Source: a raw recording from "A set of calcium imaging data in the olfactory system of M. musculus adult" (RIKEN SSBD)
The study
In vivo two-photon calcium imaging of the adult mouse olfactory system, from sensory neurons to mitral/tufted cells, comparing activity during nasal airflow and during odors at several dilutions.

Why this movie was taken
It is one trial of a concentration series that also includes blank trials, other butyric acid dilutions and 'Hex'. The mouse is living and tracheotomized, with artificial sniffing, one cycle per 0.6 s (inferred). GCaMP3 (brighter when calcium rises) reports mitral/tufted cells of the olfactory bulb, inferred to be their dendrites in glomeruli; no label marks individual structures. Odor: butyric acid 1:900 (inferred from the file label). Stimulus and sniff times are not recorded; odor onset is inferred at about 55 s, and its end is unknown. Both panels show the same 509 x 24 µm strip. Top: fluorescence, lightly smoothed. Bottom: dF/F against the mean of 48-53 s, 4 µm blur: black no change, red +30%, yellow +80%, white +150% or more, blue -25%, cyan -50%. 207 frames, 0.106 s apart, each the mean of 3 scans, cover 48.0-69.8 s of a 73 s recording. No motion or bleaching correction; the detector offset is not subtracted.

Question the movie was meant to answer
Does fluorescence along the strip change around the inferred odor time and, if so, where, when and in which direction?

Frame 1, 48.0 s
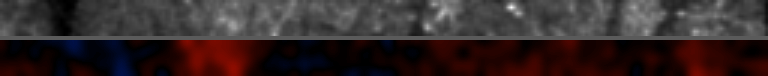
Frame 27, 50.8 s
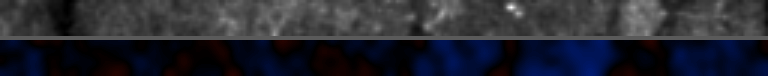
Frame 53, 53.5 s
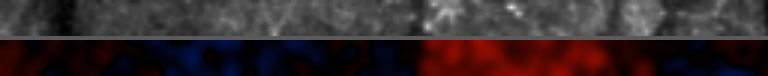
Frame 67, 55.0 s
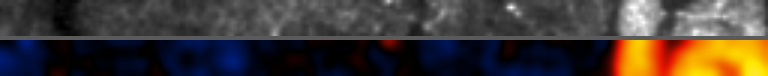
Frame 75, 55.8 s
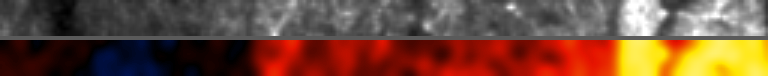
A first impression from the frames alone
Two neighbouring odor-responsive regions swap their order within the sniff and settle on a new order. Seen, using the frame-by-frame traces in the notes: the regions pulse almost together before the odor, the last stretch leads by about 0.15 s at 58-61 s, and the patch leads by about 0.1 s on consecutive cycles at 66-69.8 s. In the sheets, the last stretch is raised at 60.4 s while the patch is deeply low; late on, the patch drops (67.9-68.0, 69.2 s) while the last stretch is still raised. Known: mitral and tufted cells can change sniff phase with input strength and inhibition. Inference: relative latency is a state that odor history rewrites, not a fixed property of airflow input. The order outlasting the apparent response is the unusual part. The notes report the same order at 1:2700 and not in the blank.

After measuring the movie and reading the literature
After odor, one bulb patch pulses earlier
In three of three butyric acid trials from one mouse, one small region of the olfactory bulb restarted its air-driven rhythm about 70-95 ms earlier in each sniff than before the odor, while a neighbor that also responded strongly went back to its old timing; the cause is untested.

The decisive tests are missing: no odor trace at the nose, no receptor-axon imaging, no recorded sniffs, no second mouse. What follows is a timing result without a tested cause.

Without odor, most of this strip pulses with the 0.6 s artificial sniff. Do two adjacent regions, a narrow patch and the last stretch, change order within it? They do. Before odor the patch leads by 17-32 ms. At 58-61 s the stretch leads by 131±20 ms; by 66-69.8 s the patch leads by 100±5 ms, in 5 of 5 cycles and 12 of 12 split-half comparisons.

Timing each region against its own pre-odor phase changes the story. In 3 of 3 butyric trials the late patch is earlier, by 72±10, 95±9 and 81±9 ms, while the stretch is within error of its old time. In 0 of 2 other trials (blank, Hex) does the patch advance. So one region widens a lead it already had. The advance is present in the first weak cycles after suppression while pulses then grow several-fold.

The odor-period half is weaker. The stretch advances by 58-73 ms in 3 of 3 butyric trials, but the patch is then nearly silent and in 1:900 its residue is almost entirely removed by subtracting 40% of the neighboring rhythm. That delay may be stray light. The same subtraction leaves 61-86 ms of the late advance. Only if the whole neighboring rhythm leaked in would it fall to 19-45 ms, against 39-55% suggested by the odor-time residue.

Several facts limit the claim. The controls are not closely matched in field or focus (image correlations 0.81 and 0.84), although 1:100, at 0.78, shows the effect. Neither control had the strong burst, so butyric acid and strong exposure are not separated. Patch phase before odor also differs between blank and butyric trials. Butyric baselines show only the ordinary small lead, so lasting 'rewriting' is unsupported, and the excerpt ends after about 8 s of recovery. Three-scan averaging and blur limit precision and mix neighbors but are identical in every window, so they cannot create a shift in one region at one time.

I favor a region-specific after-effect of stimulation (inference, about 45%), with lingering odor (30%) and a changed mix of signals (20%) as serious rivals.

The record has no paper text; the probable source, Iwata et al. 2017, could not be read, and its title suggests odor-time phase is its topic. The nearest paper opened, PMC4672005, reports delays of about 4-15 ms with adaptation during odor. An advance after odor in one region beside an unmoved neighbor is what remains, in three trials of one mouse.

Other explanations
1. Residual butyric acid giving a weak, early odor response (about 30%). For: odor end is unknown; the blank responds at 55-61 s, so delivery is not clean. Against: patch amplitude grows from 62 to 69 s. Not excluded: recovery from adaptation with residue present. The blank argues only weakly, because its odor content is unknown.

2. Changed mixture within the region: early and late dendrites, or surrounding tissue (about 20%). Bleed sweep: removing 0, 40, 60, 80 or 100% of M leaves late advances of 72, 61, 50, 36, 19 ms (1:900); 95, 86, 73, 55, 35 (1:100); 81, 76, 70, 60, 45 (1:2700). The odor-time patch residual is 39-55% of M, which suggests about half as the plausible ceiling, if the patch is silent then. Bleed can therefore shrink the true advance, and heavy bleed would leave little in 1:900. In all three the late patch is not a positive mix of its pre-odor rhythm and M (coefficients for M -3.24, -1.84, -4.16). A change among dendrites inside the patch is untested.

3. Imaging or processing artefact (under 5%). Averaging 3 scans to 0.106 s and the blur are the same in all windows and movies and cannot make one region shift in one window only. They limit precision and can mix neighbors (see 2). No late patch saturation, no duplicate frames, lateral shift at most 1.0 px in the main movie but 1.5 px in 1:100. Focus change was not measured. The excerpt stops at 69.8 s, so persistence is cut off.

4. Chance wandering (under 3%). Sliding windows in the blank and Hex stay within -40 to +35 ms; butyric late windows are 100-134 ms.

5. Pump or animal-state change (under 5%): stretch phase returns to baseline in 3 of 3 butyric trials.

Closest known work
Nearest paper opened: PMC4672005 (passages). Same: mitral/tufted sniff timing changes with exposure. Differs: adaptation over seven sniffs delays excitatory responses (median 4.1 ms; 15.3 ms for sharp ones) during odor. Left as new, subject to the unread source: an advance of 70-95 ms after the response, in one region and not in its neighbor, in 3 of 3 butyric trials.

Others:
- Iwata et al. 2017 (not opened, no PMC id found): airflow-locked phase and odor identity by title; post-odor content unknown.
- Patterson, Lagier and Carleton 2013, PMC3761593 (not opened; title): odor afterimage; relative phase not checked.
- PMC6397952 (passages): responses to concentration decrements, read from spike counts per sniff; not a seconds-long phase shift.
- PMC7378796 (passages): respiration-locking and phase preference; no odor after-effect in passages read.
- PMC3610170 (passages): sniff-locked glomerular calcium; offset responses due to sniff bursts, unlike the regular rhythm here.
- PMC12236928 (passages): post-odor similarity among sister cells, not phase.
- PMC13116878 (passages): stable basal glomerular activity map; not sniff phase.

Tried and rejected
- A new order: rejected; a 20-30 ms patch lead exists in 3 of 3 butyric baselines.
- Both regions moving late: rejected; stretch unchanged in 3 of 3.
- A genuine odor-time delay of the patch: not established; possible bleed.
- Phase following amplitude alone: not supported (blank).
- Bleed alone explaining the late advance: not supported up to about half of M; at 100% of M it would leave 19-45 ms.
- Motion, saturation, duplicate frames: checked, not the cause.
- Stretch phase around 62-64 s: not used; rhythm almost absent (0.005 F0).
- The blank's bleed-subtracted values and Hex's at high fractions: not used; residual amplitude too small.
- Not testable: see the first line of best_explanation.

